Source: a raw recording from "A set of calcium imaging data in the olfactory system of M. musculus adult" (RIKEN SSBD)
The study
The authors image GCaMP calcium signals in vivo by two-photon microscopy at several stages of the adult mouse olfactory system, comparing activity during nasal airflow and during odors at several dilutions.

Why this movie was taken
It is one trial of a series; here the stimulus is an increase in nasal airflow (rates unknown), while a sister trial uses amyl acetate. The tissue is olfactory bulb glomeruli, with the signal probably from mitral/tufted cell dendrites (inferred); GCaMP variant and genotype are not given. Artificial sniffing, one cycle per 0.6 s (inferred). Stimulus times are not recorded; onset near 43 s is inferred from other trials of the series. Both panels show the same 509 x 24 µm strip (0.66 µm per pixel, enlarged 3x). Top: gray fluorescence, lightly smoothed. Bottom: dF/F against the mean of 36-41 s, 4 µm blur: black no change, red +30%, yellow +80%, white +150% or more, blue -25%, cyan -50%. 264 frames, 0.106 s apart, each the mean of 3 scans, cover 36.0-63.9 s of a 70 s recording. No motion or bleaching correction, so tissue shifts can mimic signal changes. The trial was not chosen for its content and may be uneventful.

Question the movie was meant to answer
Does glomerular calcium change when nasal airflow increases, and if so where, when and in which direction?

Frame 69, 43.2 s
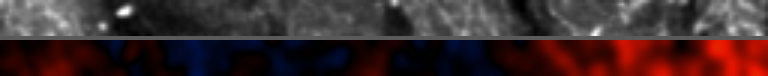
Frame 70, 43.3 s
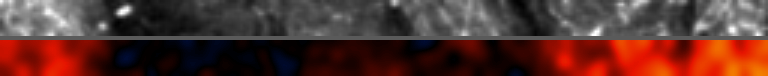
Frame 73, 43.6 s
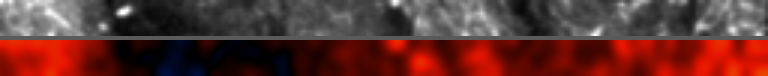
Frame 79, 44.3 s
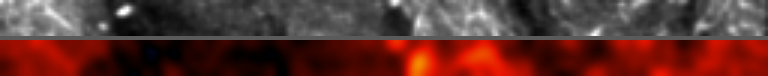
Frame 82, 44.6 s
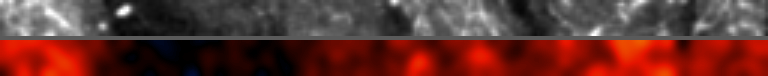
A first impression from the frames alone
One glomerulus switches sniff phase with the response and later switches back. Seen: at rest this glomerulus pulses about 3% nearly half a cycle out of step with its neighbour. From 43.2 s it rises with the neighbour to about 48%, and its shrinking pulses stay early. From 56.9 s it again peaks while the glomerulus beside the bright spots is near its trough. Known: early inhibition and later input can shape sniff timing in mitral/tufted cells. Inference: stronger flow probably recruits a second, early, fast-adapting input on top of a resting late input or release from inhibition. A phase that depends on flow would make a timing code for odor ambiguous unless flow is also known.

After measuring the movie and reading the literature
More airflow shifts one glomerulus's sniff timing
In one recording from one mouse, one of three smell-processing units that pulsed clearly with each artificial sniff moved its pulses by about a third of a cycle when nasal airflow was turned up, then returned near its old timing, while the other two kept theirs.

The tests that would settle this, a repeat airflow trial with a sniff trace and separate axon imaging, cannot be run here. What follows is one glomerulus in one airflow trial.

At rest three regions pulse clearly with the artificial sniff. L and N peak within 50° of each other; the far-end glomerulus F peaks half a cycle from L and 0.4 of a cycle from N. The sister odor trial shows the same order, so it is a stable property.

When airflow rises at 43.2 s all three brighten together. For two seconds F's pulses coincide with N's, then shrink and drift about 35° ahead of N. From 57 s F is again near its resting phase. Averaged, F sits at 326°, 79° and 350°; N and L stay within 14°. Of 10 tiles locked in all epochs, the two in F move 112-114° and the other eight 0-8°. The shift is far beyond split-half noise and does not depend on detrending. The return leaves F 17-24° late, so it is near rather than proven complete.

Lateral movement predicts at most 0.02% in F. Removing 20-30% of N's light leaves a 93-104° shift, but removing 50% leaves 59°, and the odor trial cannot exclude such leak because leak and F's own pulse could cancel. The dark gap makes that much scatter unlikely; responsive dendrites beneath F remain possible. Averaging and excerpting treat all regions alike and cannot move F alone.

Odor shrinks F's pulse from 4.3% to 1% and does not move it onto N's phase, although F brightens by about 30%. M2, unlocked at rest, gains pulses in airflow, so F is not the only region whose pattern changes; it is the only one of three with a resting phase that moves.

The cause is inferred: a late drive or release from inhibition at rest, plus an early adapting input recruited by flow. Against the simple form, the late component falls nearly to zero at onset in a descriptive fit. Inhibition is not demonstrated, and the coding claim is untested.

The source is very probably Iwata et al. 2017, which I could not read. A later paper says it found phase unchanged by airflow rate. N and L obey; F does not. The nearest paper opened, Courtiol et al. (PMC3027679), found that more clean airflow changed the respiratory pattern of 55.6% of mitral/tufted units, so the kind of effect is known. What remains new is one glomerulus whose phase moves and nearly returns within a trial.

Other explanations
1. SINGLE INPUT WITH FLOW-DEPENDENT LATENCY. For: mitral/tufted latency varies with sniffing in print. Against: about 190 ms while N and L move <=14°, and the jump onto N's phase. About 12%.
2. LIGHT FROM N OR OUT-OF-FOCUS DENDRITES. Against: N's pulse only goes from 7.0 to 8.0%, and the F change would need 4.5 times the N change. Subtracting 20-30% of N from F leaves a 93-104° shift. For: at 50% subtraction the shift falls to 59°, and F's odor pulse becomes 5.2% at 64°. So the odor trial does not by itself bound leak: leak and F's own pulse could partly cancel there. The dark gap between N and F is at most about a quarter of N's linear brightness (inference), so 50% is unlikely, but dendrites under F itself cannot be excluded. About 14%.
3. CHANGED INHIBITION WITHOUT NEW EARLY EXCITATION. For: F adapts fastest and falls below rest. Against: F rises with its neighbours. About 10%.
4. MOVEMENT OR FOCUS. Lateral sniff-locked motion predicts <=0.02% with steady phase; spot brightness varies <=0.35% in this trial. F's spatial pattern keeps r=0.992 rest-airflow and 0.991 rest-late, no worse than N or L; it is below the within-rest 0.997-0.999, as a calcium change also gives, so slow focus drift is limited but not excluded. About 3%.
5. NOISE OR DETRENDING. About 1%.

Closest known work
NEAREST OPENED: PMC3027679. Rat, single mitral/tufted units, deodorized air: raising nasal flow changed the respiration-related spontaneous pattern in 55.6% of cells. Same: airflow alone changes sniff-locked patterning. Left as new: a tracked glomerular calcium phase that moves and nearly returns within one trial at fixed sniff rate (1 glomerulus).
Iwata et al. 2017 (not in the open collection, not opened): same data series; reported conclusion is phase constancy with airflow rate. It is also said to describe a phase advance with FREQUENCY of artificial airflow (PMC7378796).
PMC7378796, opened: sniff-locked calcium and a temporal shift between anesthetized and awake; mitral phase advance to odor is thought to reflect baseline inhibition. No airflow step.
PMC6597857, opened: artificial inhalation; some cells are suppressed by clean-air inhalation. Flow not varied.
PMC6325545, opened: latency varies with sniff duration, with odor.
PMC3432043, opened: proposes direct activation or indirect surround inhibition behind sniff patterns. No flow change.
PMC12506969, opened: secondary account of the source. PMC13116878, opened: cites Iwata for airflow responses in about 50% of glomeruli at OSN axons and 80% at mitral dendrites.

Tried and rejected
Lateral motion, brightness modulation, sub-region mixing, sniff-clock slip, detrend and window choice, split-half noise, saturation, duplicate frames. Leak from N: 20-30% rejected as the whole cause; 50% or dendrites under F not rejected by measurement. My earlier statements that the odor trial caps leak at about 15% and that the return is 'statistically complete' are withdrawn. PROCESSING: 3-scan averaging (5.7 samples per cycle), strip excerpting, smoothing and dF/F act alike on all regions in all epochs and cannot move F's phase alone; smoothing can leak light over a few micrometres only. The source's full text was not found; PMC6596515 is not open.

